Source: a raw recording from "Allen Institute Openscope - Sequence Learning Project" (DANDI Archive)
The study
Head-fixed mice on a running wheel passively watch three 2 s greyscale natural movie clips (A, B, C) while a multi-plane two-photon microscope images four visual cortical areas at two depths each. Random-order sessions come before and after training sessions, in which A-B-C repeats for 50 min, followed by 20 min of random order.

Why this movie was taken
It is one of many recordings, not chosen for its content, and may be uneventful. It is from a training session (repeats 190-200 of 500, 19 min in; no earlier training session on record). Awake female mouse 686385, 158 days old, Cux2-CreERT2;Camk2a-tTA;Ai93(TITL-GCaMP6f); primary visual cortex, 175 µm deep. GCaMP6f in upper-layer excitatory neurons brightens when a cell fires. Left: fluorescence, fixed contrast. Right: same field as dF/F against each pixel's median in this clip, black 0% to white +57%; flickering speckle is noise. Pixels 1.2 µm. 142 frames, 0 to 59.26 s, about 0.42 s apart, each averaging 4 raw frames, so fast events are blurred; motion-corrected by the authors, cropped, shrunk and smoothed. Clips run back to back: B from -1.2 s, C 0.8, A 2.8, B 4.8, and so on every 2 s. Mean running speed per 3 s is 0 to 1 cm/s.

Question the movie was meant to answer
Do cortical neurons come to predict a learned sequence, and is any such prediction common to several areas? For this clip: which cells, if any, brighten, when, and is there any relation to the clips?

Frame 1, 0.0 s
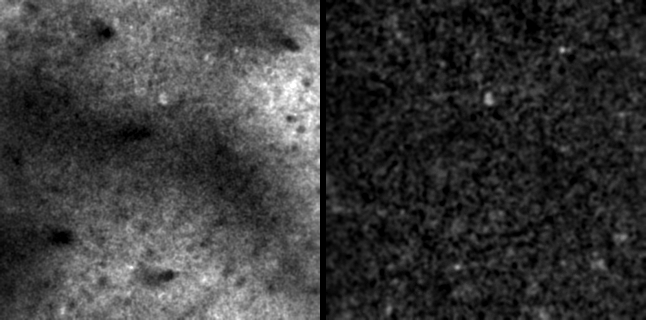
The tissue is upper layer 2/3 of primary visual cortex in an awake, nearly stationary mouse. Its Cux2-lineage excitatory neurons receive visual drive through thalamus and layer 4, along with recurrent and feedback input, while local inhibition keeps their firing sparse. Spikes open voltage-gated calcium channels, and GCaMP6f brightens as it binds the incoming calcium, then fades over several hundred milliseconds. Much of the diffuse fluorescence is neuropil, the mesh of labelled dendrites and axons. Compact dark gaps are probably vessels or unlabelled cell bodies, and the broad dim band is probably the shadow of a vessel nearer the surface.

After about 190 repeats of A-B-C, the order could be familiar. Prediction might appear as activity before an expected clip or as altered responses to it, but fixed order alone cannot separate this from ordinary visual tuning.

Now, 1.2 s into clip B, most somata are quiet, but the tissue as a whole sits about 7% above its clip median, so many labelled dendrites and axons are probably active together. One compact, probably soma-sized spot stands out and is also visible in raw fluorescence, so a neuron there has probably fired recently. A few fainter spots, one near the field's edge, could be weakly active cells, processes or noise. One moment cannot link any of this to clip B.

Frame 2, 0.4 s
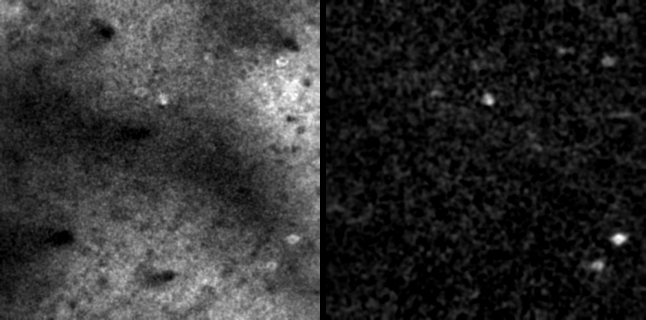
A small, scattered group of layer 2/3 neurons is now active late in clip B, about 1.6 s after its onset. Two neighbouring cells that were only faint patches at 0.0 s now stand out in dF/F, the one nearer the field's edge strongly, and a third has appeared near the brightest neuropil. All three show as rings in raw fluorescence, as expected when GCaMP6f fills the cytoplasm but is kept out of the nucleus, so these are cell bodies. The rise within one 0.42 s step fits calcium entry during a short burst of spikes.

The cell active at 0.0 s is still bright, which means continued firing or slow calcium clearance. Meanwhile the tissue-wide signal falls from about 7% to 3% above its median, so these somata peak while the surrounding dendrites and axons are already quietening. The recruitment is sparse and not a spill-over of brightening neuropil. Drive from clip B, anticipation of C and spontaneous firing all remain possible.

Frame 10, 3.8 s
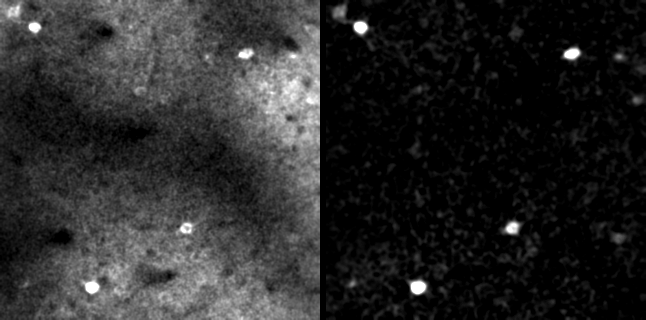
Layer 2/3 passes through sparse, staggered firing in clip C into a stronger burst early in A. The late-B group fades together by 0.8 s, consistent with its cells ceasing to fire and clearing calcium, while the tissue-wide signal falls below its median.

An upper-left cell is active 0.5 to 0.9 s into C and weakly again near its end. Late in C, at 2.5 s, an upper-central soma fires strongly and cells at the field's corner and top border light up. At A onset the tissue-wide signal rises by nearly 4% and another cell at the top border fires. By 0.6 s into A, a previously quiet lower-left soma saturates the display, an upper-right soma is almost as strong, and the late-B edge cell brightens again moderately. Faint streaks around the saturated soma, probably its dendrites, are mostly gone by 1.0 s into A, when two more somata have lit up strongly.

The staggered recruitment suggests different cells following different moments of the movie, probably through visual drive amplified by recurrent input. One pass cannot separate that from spontaneous firing. The late-C firing could be tuning to C or anticipation of A.

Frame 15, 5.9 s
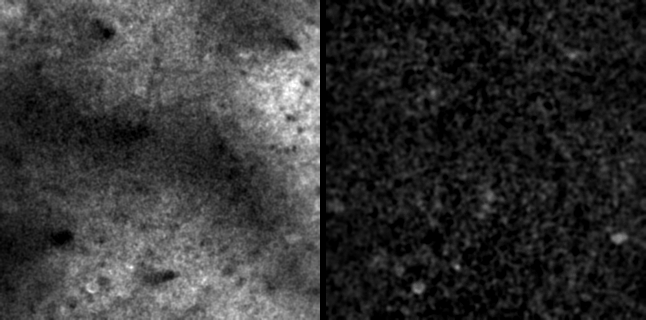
The burst early in clip A is brief: most of its neurons stop firing, and by 4.6 s, late in A, the layer 2/3 network is almost silent, with the tissue-wide signal about 2% below its median. One strongly active soma drops to background within 0.42 s, while another takes two steps to fade. Either that cell fired a little longer or it had more calcium to clear by pumps and buffers.

The upper-right early-A cell brightens again at 5.0 s, about 0.2 s into B, and fades over the next second. A renewed response to B is plausible, but frame averaging leaves late-A or anticipatory spikes possible. The upper-left cell seen in C also brightens weakly 0.7 s into B. By 1.1 s into B, the lower-left A cell has faintly returned and the edge cell, the strongest late in the previous B, has begun to brighten.

The tissue-wide signal climbs steadily to about 5% above its median, scaling with local brightness, as expected of shared drive to labelled neuropil. In other V1 recordings, neuropil follows visual stimuli more reliably than neighbouring somata [PMC5519560]. The raised signal in the previous B makes a link to that clip worth testing on later passes.

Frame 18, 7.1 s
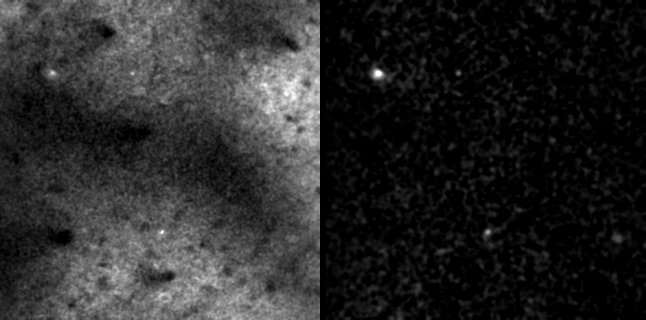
Two widely separated layer 2/3 neurons fire strongly late in clip B, then fall quiet as C begins. Both were already weakly bright at 5.9 s and saturate dF/F at 6.3 s, 1.5 s into B, so each probably fired a burst that flooded its cytoplasm with calcium. By 6.7 s the longest-lasting A cell has dimmed to a ring, while the edge cell stays strong. By 7.1 s the first is lost and the second only faint. The different decays probably reflect when firing stopped and how much calcium remained.

The edge cell is the one that led the neighbouring pair late in the previous B, so it has now fired at this phase twice, while its neighbour stays quiet. A few other somata glow weakly in passing. At 7.1 s, 0.3 s into C, the upper-left cell lights up, close to the phase at which it fired in the previous C.

The tissue-wide signal falls from about 5% to 1% above its median across the B-to-C change, as in the previous B. Somatic and neuropil calcium therefore follow a similar course here, which fits a common visual drive late in B.

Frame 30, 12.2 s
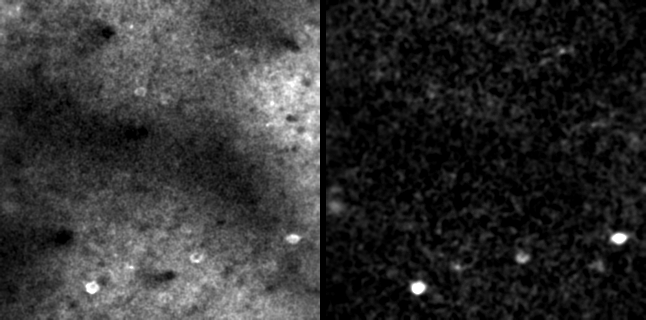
Layer 2/3 again fires strongly in A, and the edge soma gives its late-B burst for a third successive B clip. Dark through C and A, it saturates dF/F at 12.2 s, 1.4 s into B. The lower-left soma is strong by 0.4 s into A, fades by 10.5 s and returns with the edge cell, repeating its A-then-late-B pattern. Repeated visual tuning, with some firing pattern set by recurrent input, could explain this without prediction, and a few passes remain limited evidence.

The upper-right soma also saturates in A, dims, then recovers 0.5 s into B, much as in the previous cycle, which suggests renewed spiking. The upper-left cell, active until 0.8 s into C, fires strongly again at that moment in B, so its firing is not tied to one clip. Another soma fires mid-C, fades, and flashes again at A onset.

Late in C, the corner soma fires at the same phase as in the previous C, joined by a spot beside the bright neuropil. The tissue-wide signal rises then and stays up into A onset, falls to its minimum late in A, and climbs again in late B, so a shared input recurs at two points in the cycle.

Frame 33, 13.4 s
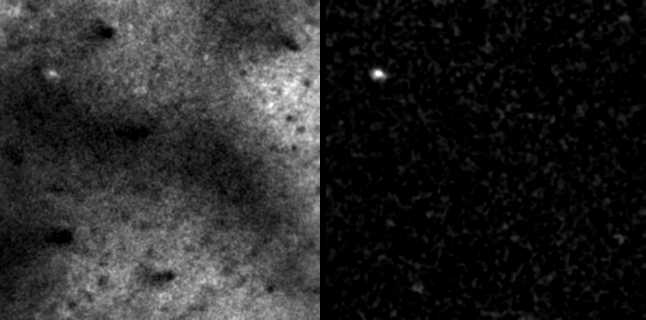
The late-B group falls silent as clip C begins, and firing passes to a different layer 2/3 cell. The lower-left soma stays saturated at 12.6 s, 1.8 s into B, so it probably spiked almost to the end of the clip. Both it and the edge soma then dim by 13.0 s and are nearly at background by 13.4 s. Their parallel decay fits firing ending near the B-to-C change while calcium is cleared; the middle soma had already faded by 12.6 s.

The upper-left cell appears at 13.0 s, 0.2 s into C, and brightens further by 13.4 s. It occupies the same place as the cell active early in the two previous C clips, so it now has three successive early-C responses despite its extra firing in B. A faint neighbour, already visible in late B, fades.

The tissue-wide signal again falls from B into C. The early-C cell brightens against this fall, so its rise reflects its own spiking rather than a general brightening. It comes on after the clip has begun, within the limit of 0.42 s frames, which is what visual drive predicts.

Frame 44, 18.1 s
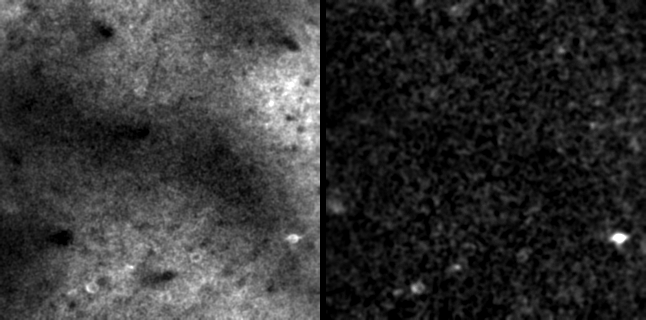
The same layer 2/3 neurons take their turns again, which strengthens the case for reliable tuning to moments in the clips. The early-C cell is nearly silent by 13.9 s, when a different soma saturates 1.1 s into C and then fades; the corner soma follows late in C, as in the two previous C clips. The lower-left soma then saturates dF/F by 15.1 s, 0.3 s into A, with a faint streak beside it that is probably a calcium-filled dendrite. It stays strong at 16.0 s, fades sharply by 16.4 s, and returns weakly at 18.1 s, 1.3 s into B, again showing its A-then-late-B pattern.

The edge soma saturates at that same moment, its fourth late-B burst in four successive B clips. The upper-right soma fires moderately in A and glows again 0.4 s into B, near its phase on the last two passes.

Late A is again almost silent and the tissue-wide signal falls about 5% below its median, then climbs to 5% above it by 18.1 s. This recurring rise supports a neuropil input tied to B. Timing this consistent makes spontaneous firing unlikely for the edge cell, but fixed order still cannot separate visual drive from prediction.

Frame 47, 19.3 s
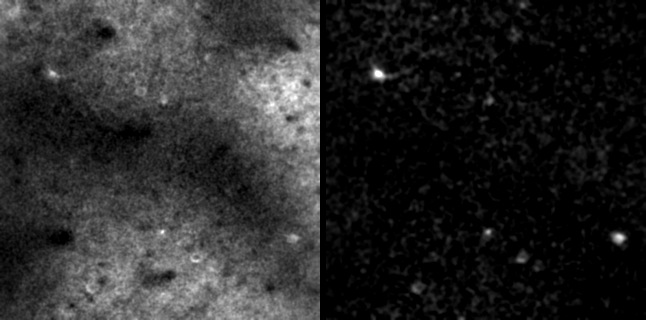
The late-B group fires again and hands over to the early-C cell, now for a fourth successive B-to-C change. By 18.5 s, 1.7 s into B, the lower-left soma has jumped from weak to saturated dF/F beside the still-saturated edge soma, so it probably burst later than its neighbour. An upper-central soma also saturates there but is faint by 18.9 s, which suggests a shorter burst. It matches the cell that was active late in the very first B, so its response may be intermittent. The other two fade more gradually into C, the lower-left faster, as calcium is cleared.

A lower-central ring-shaped soma brightens briefly around C onset. The upper-left cell is undetectable 0.1 s into C but strong by 0.5 s, with a short streak that is probably a dendrite. This delayed, recurring onset fits visual drive to early C better than anticipation, though 0.42 s frames limit the timing.

The tissue-wide signal drops across the change again, from about 5% above its median to none, so activity in the labelled neuropil ends with the late-B group.

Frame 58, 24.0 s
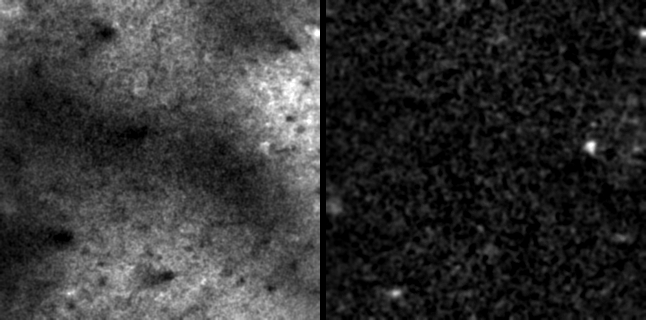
Layer 2/3 firing again moves from the early-C cell to the lower-left soma in A, but by 1.2 s into the next B clip the usual late-B burst has not begun. The early-C cell is strong 1.0 s into C and weak by 1.4 s, when a mid-left soma and the spot beside the bright neuropil glow briefly; the corner soma follows late in C. The lower-left soma is faint 0.2 s into A, saturates dF/F by 0.6 s and is nearly at background by 22.3 s, a shorter response than on the last pass. The upper-right soma, active in the earlier A clips, does not join, so A responses vary from cell to cell.

The end of A is less quiet than before: a soma at the lower border fires strongly at 22.7 s and decays into B. A cell near the bright neuropil then lights up 0.7 s into B. At 24.0 s, 1.2 s into B, others stand out: one beside the bright neuropil, one at the upper-right edge and a neighbour of the lower-left soma. The edge soma is only faint, perhaps before its burst. The tissue-wide signal rises to about 4% above its median, as in earlier B clips.

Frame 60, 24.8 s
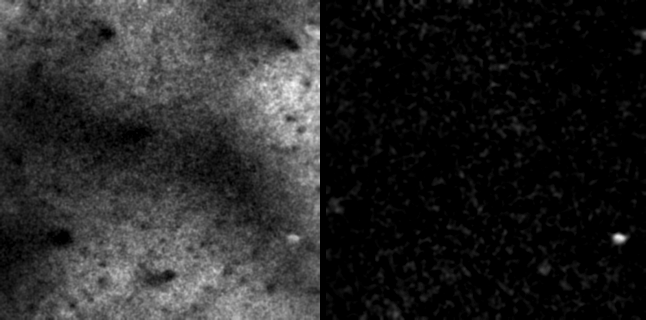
The edge soma fires its late-B burst for a fifth successive B clip. It jumps from faint to saturated dF/F by 24.4 s, 1.6 s into B, and is still strong but dimming as C begins, which fits calcium clearance after spiking slows. A different soma at the top border saturates at nearly the same phase and is almost gone by 24.8 s, a briefer burst. It is not the upper-central cell of the last B, which stays near background this time, so different cells accompany the edge cell on different passes.

The lower-left soma joins only weakly, as a faint ring at 24.4 s, well below its saturating late-B bursts on the three previous passes, so this part of its response varies in strength. The cell beside the bright neuropil vanishes in one 0.42 s step, as other briefly active somata have done, so it probably fired only a few spikes.

The tissue-wide signal falls from about 4% above its median to just below it. The early-C cell is not yet visible, which gives no sign of anticipatory firing.

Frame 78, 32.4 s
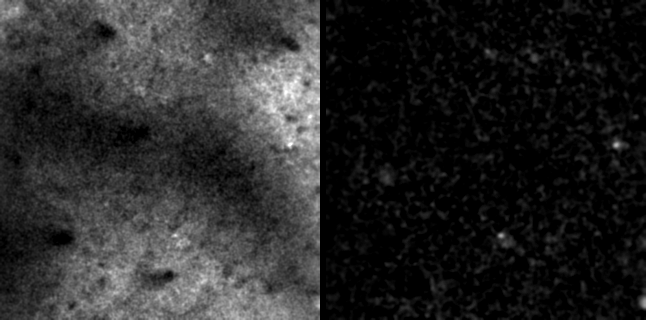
Layer 2/3 runs through another full cycle: a weak early-C response, a strong early-A burst and a late-B burst. The upper-left cell is only faint 0.4 to 0.8 s into C, so its gain has dropped. The spot beside the bright neuropil and the corner soma fire late in C, and a lower-right soma flashes at A onset. The lower-left soma then saturates dF/F 0.5 s into A at 27.3 s, its fifth successive A clip, with fine streaks that are probably calcium-filled dendrites. The upper-right soma is weak at that moment but saturates 0.4 s later. By 28.6 s, late A is nearly silent again, with only a remnant of calcium in the lower-left soma.

The upper-right soma glows again early in B. At 30.3 s, 1.5 s into B, the edge soma fires strongly for a sixth successive B clip, while the lower-left soma barely joins. The tissue-wide rise is smaller here, about 2%, so the neuropil response varies in strength too.

In the next C, an upper-central soma and a lower-right soma fire around 0.7 s, the early-C cell is only faint, and the spot beside the bright neuropil and the corner soma return 1.6 s into the clip, supporting late-C tuning.

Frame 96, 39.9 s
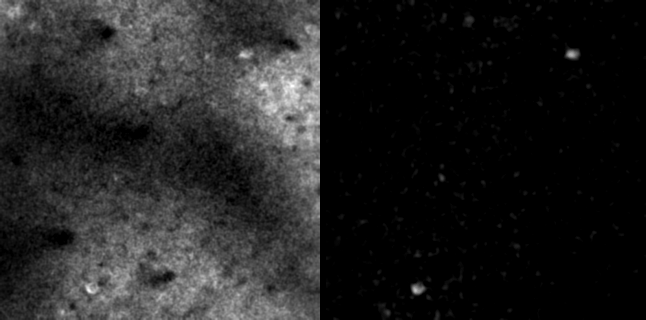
Layer 2/3 again cycles through much the same clip-linked activity. The lower-left soma saturates dF/F 0.4 s into A at 33.2 s and again 0.7 s into the next A, its sixth and seventh successive A clips, and is fading 0.4 s later. The upper-right soma joins both times, weakly then strongly, so it probably shares A drive with varying gain.

The edge soma brightens at 36.1 s, 1.3 s into B, and saturates by 36.6 s, its seventh successive late-B burst. The lower-left soma is silent there, so its late-B response has faded away while its A response remains full. Its late-B drive has probably weakened, since the cell can still fire. A cell near the bright neuropil repeats its early-B response of 23.5 s, and the tissue-wide signal peaks at 36.1 s.

The early-C cell returns weakly 0.6 s into C. Two upper-central ring-shaped somata are strongly active at 38.7 s, at the end of C. One was already rising 0.5 s earlier and had fired near the end of the first C, which fits late-C drive, though anticipation of A is possible. A top-border cell follows 0.3 s into A.

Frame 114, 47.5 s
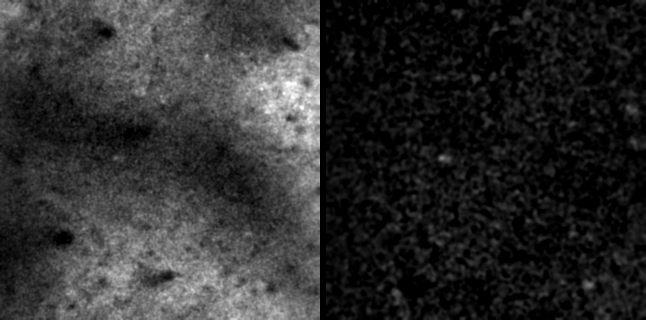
Layer 2/3 repeats its late-B to early-C handover, and then the two main A cells part ways. Both fade to near background by 40.3 s, still within A, when the tissue-wide signal falls almost 6% below its median. The edge soma is weak 1.2 s into B and saturates dF/F at 42.4 s, 1.6 s into B, its eighth successive late-B burst, just after the tissue-wide signal peaks. By 43.7 s, 0.9 s into C, it is silent and the early-C cell is strongly active again, with a weaker central soma. These returns fit visual tuning, with responses varying from pass to pass.

The lower-left soma shows no signal at any sampled moment of this A, so it skipped the clip after seven successive responses. The upper-right soma instead fires strongly, 0.6 to 1.0 s into A, with weaker companions. The clip therefore still drove the network, and the lapse belongs to one cell rather than to a general loss of responsiveness.

By 47.5 s, 0.7 s into B, the tissue-wide signal is climbing, with only a few faint spots, as expected of input to the neuropil that is building before the late-B burst.

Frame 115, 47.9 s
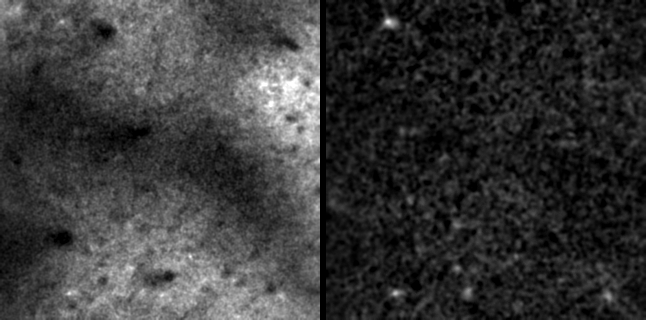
Layer 2/3 recruits a new sparse group midway through clip B, 1.1 s after its onset. An upper-left soma undetectable in dF/F 0.42 s earlier is now the brightest cell, with a matching spot in raw fluorescence, so it probably fired a short burst. It lies some 60 µm from the early-C cell, which stays dark, so this is a different neuron that had not clearly fired before.

A spot low in the field brightens from a faint patch. It is the neighbour of the lower-left A cell, also active 1.2 s into B at 24.0 s and weakly at 18.5 s, so it probably has its own mid-B tuning; the A cell itself stays near background. Two weaker spots also appear low in the field, while the central spot from 47.5 s nearly vanishes.

The tissue-wide signal doubles to about 6% above its median, one of the largest rises so far, and at the same phase as in earlier B clips. It scales with local brightness and leaves the fine texture intact, so a strong, shared input to labelled dendrites and axons explains it better than a focus shift.

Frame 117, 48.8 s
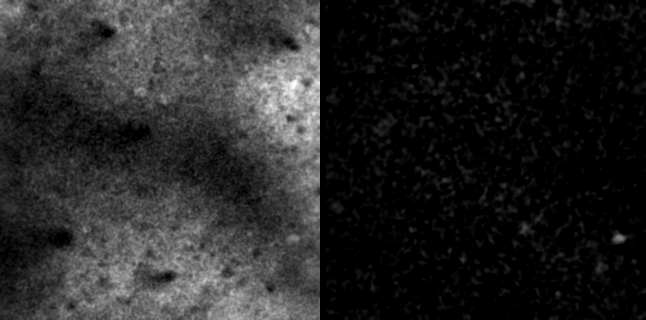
Layer 2/3 repeats its late-B burst, chiefly through one neuron. The edge soma is undetectable 1.1 s into B, becomes the brightest cell in dF/F by 48.3 s, 1.5 s into B, and is dimmer but still visible as C begins. This is its ninth successive B clip at this phase, weaker than most, and strongly supports tuning to a late-B moment, with calcium clearing once spiking slows.

The mid-B group is transient. The upper-left cell drops almost to background within 0.42 s, which suggests a very short burst, and a weaker lower-right soma fades by C onset. The neighbour of the lower-left A cell fades as well, and the A cell again takes no clear part in late B.

The tissue-wide signal is still about 6% above its median at 48.3 s and falls below it by 48.8 s. So rapid a loss fits synchronous activity in the neuropil ending near the B-to-C change, while the edge soma, with more calcium to clear, outlasts it. No early-C cell is visible at C onset, giving no sign of anticipation.

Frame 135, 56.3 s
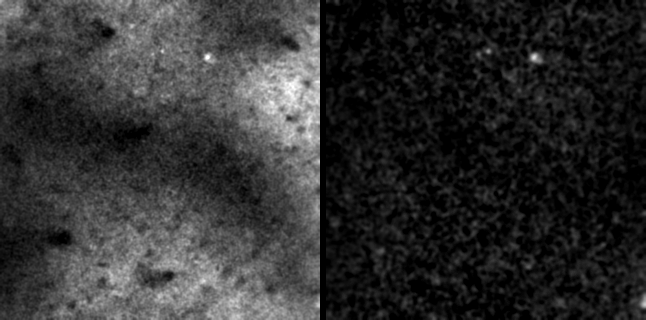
Layer 2/3 returns to its full cycle. The early-C cell, dark at C onset, fires moderately 0.8 s into C, a mid-left soma is faint at 1.2 s, and the corner soma fires 1.6 s into C. A top-border cell saturates at A onset, as on several earlier passes. The lower-left soma then saturates dF/F 0.5 s into A at 51.3 s, so its missing signal in the previous A was a skipped response, not lost tuning. By 0.9 s into A the upper-right soma and an upper-left soma saturate with it, and by 52.5 s most calcium has cleared and late A is quiet again.

The upper-right soma fires once more 0.6 s into B, as in several earlier B clips. Late B is weak: the edge soma only glows at 54.2 s, its faintest response in ten B clips, while an upper soma fires strongly 0.4 s later. The tissue-wide signal rises by only about 3%. The early-C cell does not appear in the next C, its first clear miss.

At 56.3 s, 1.5 s into C, the tissue-wide signal reaches nearly 8% above its median, with the corner soma and an upper-central soma active. A late-C input therefore recurs as well as the B-locked one, and could reflect late-C content or anticipation of A.

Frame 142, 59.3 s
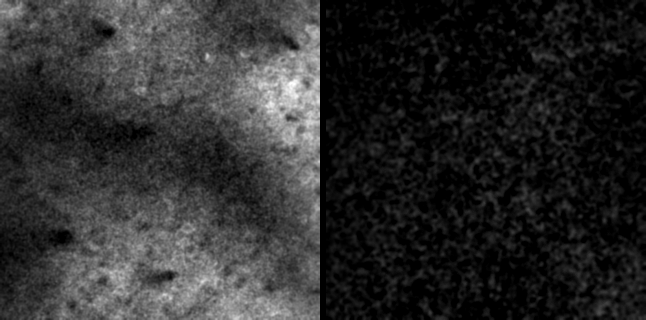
Layer 2/3 ends the recording with a weak A response. The upper-central spot vanishes within 0.42 s, late in C, probably after a brief burst, while the corner soma, active late in every C so far, fades to a trace.

Around A onset a top-border cell brightens, and the tissue-wide signal stays about 3% above its median to 0.4 s into A, when no neuron yet stands out strongly. By 0.8 s the upper-right soma fires moderately, with a weaker soma at the upper edge, and both then fade. The lower-left soma shows no signal at any sampled moment, its second missed A clip in three. Late A is nearly silent again.

The tissue-wide signal rises around B onset with a few weak spots that are gone 0.5 s later. Rising this early, it is hard to credit to visual drive from B alone; late-A input or spontaneous activity could contribute.

Across the minute, late-B, late-C, early-C and A responses each recur on most or all passes with variable strength, and the neuropil rises with B every time. This is strong evidence for clip-locked activity, but fixed order leaves prediction untested.

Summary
Layer 2/3 excitatory neurons in V1 combine visual, recurrent and feedback input while inhibition keeps firing sparse. Spikes admit calcium, and GCaMP6f brightens, then fades as calcium is cleared. Over about ten A-B-C cycles, a few somata took turns above a quiet population. A soma at the field's edge became active about 1.3 to 1.6 s into all ten B clips (0.4 to 54.2 s), most weakly in the last. A lower-left soma fired in eight of ten A clips, missing those at 44.8 and 56.9 s; an upper-right soma fired in nine, often again early in B. An upper-left cell followed C onset by 0.2 to 0.9 s in nine of ten passes, three of them weakly, and sometimes fired in B. A corner soma fired late in every C, faintly at 44.6 s. Diffuse neuropil fluorescence rose 2 to 7% above its median during every fully sampled B clip, peaking 1.1 to 1.6 s in, and was usually lowest late in A. The image showed no lateral drift or loss of fine texture that would suggest focus shifts.

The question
Partly. Recurring responses at fixed clip phases, in at least a dozen cells or cell parts, make purely spontaneous firing very unlikely. In other V1 recordings, too, nearly all neurons respond selectively to segments of a natural movie [PMC10619982].

Prediction is not answered here, because the order never changed. A random-order recording from the same mouse and tissue ten days later favours visual drive for part of it: the neuropil rose about 1 s into B whatever came before, a soma matching the upper-right cell fired in seven of nine A clips, none preceded by C, and one matching the early-C cell fired clearly in three of four C clips, none preceded by B. Those matches rest on position and are probable, not certain. The early-C cell was also dark at C onset at 18.9, 24.8 and 48.8 s, giving no sign of anticipation. In another study, L2/3 of V1 trained on grating sequences for days became more active when an expected element was omitted [PMC10849505]; this clip contains no such test. One plane in V1 cannot show whether prediction is shared across areas.

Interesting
1. Neuropil often rose again late in C, before or at A onset (8.4, 56.3 s), together with the corner soma. In the random-order recording it fell late in C in the three trials available. This could be anticipation of A, or late-C drive that varies with brain state. Confidence is low because of the few trials and the ten-day gap. Test with many random-order C clips, C followed by grey, and pupil size.

2. The lower-left soma saturated in late B at 6.3, 12.2 and 18.5 s, fell to about 22% at 24.4 s and 14% at 30.3 s, and was near background in later B clips, while its A response stayed saturating until 39.5 s and again at 51.3 s. The neuropil response to B recovered by 47.9 s, so the loss is probably specific to one of this cell's inputs, through adaptation or plasticity. Confidence is moderate for the decline, low for the cause. Test with trial-by-trial traces across the session.

3. Late A was usually almost silent and neuropil was lowest then (4.6, 16.4, 40.3 s), though a border soma fired at 22.7 s. Weak visual drive, inhibition or adaptation could explain it. Confidence in the pattern is moderate, but low in any cause. Test with late A shown alone or in random order, while recording interneurons.

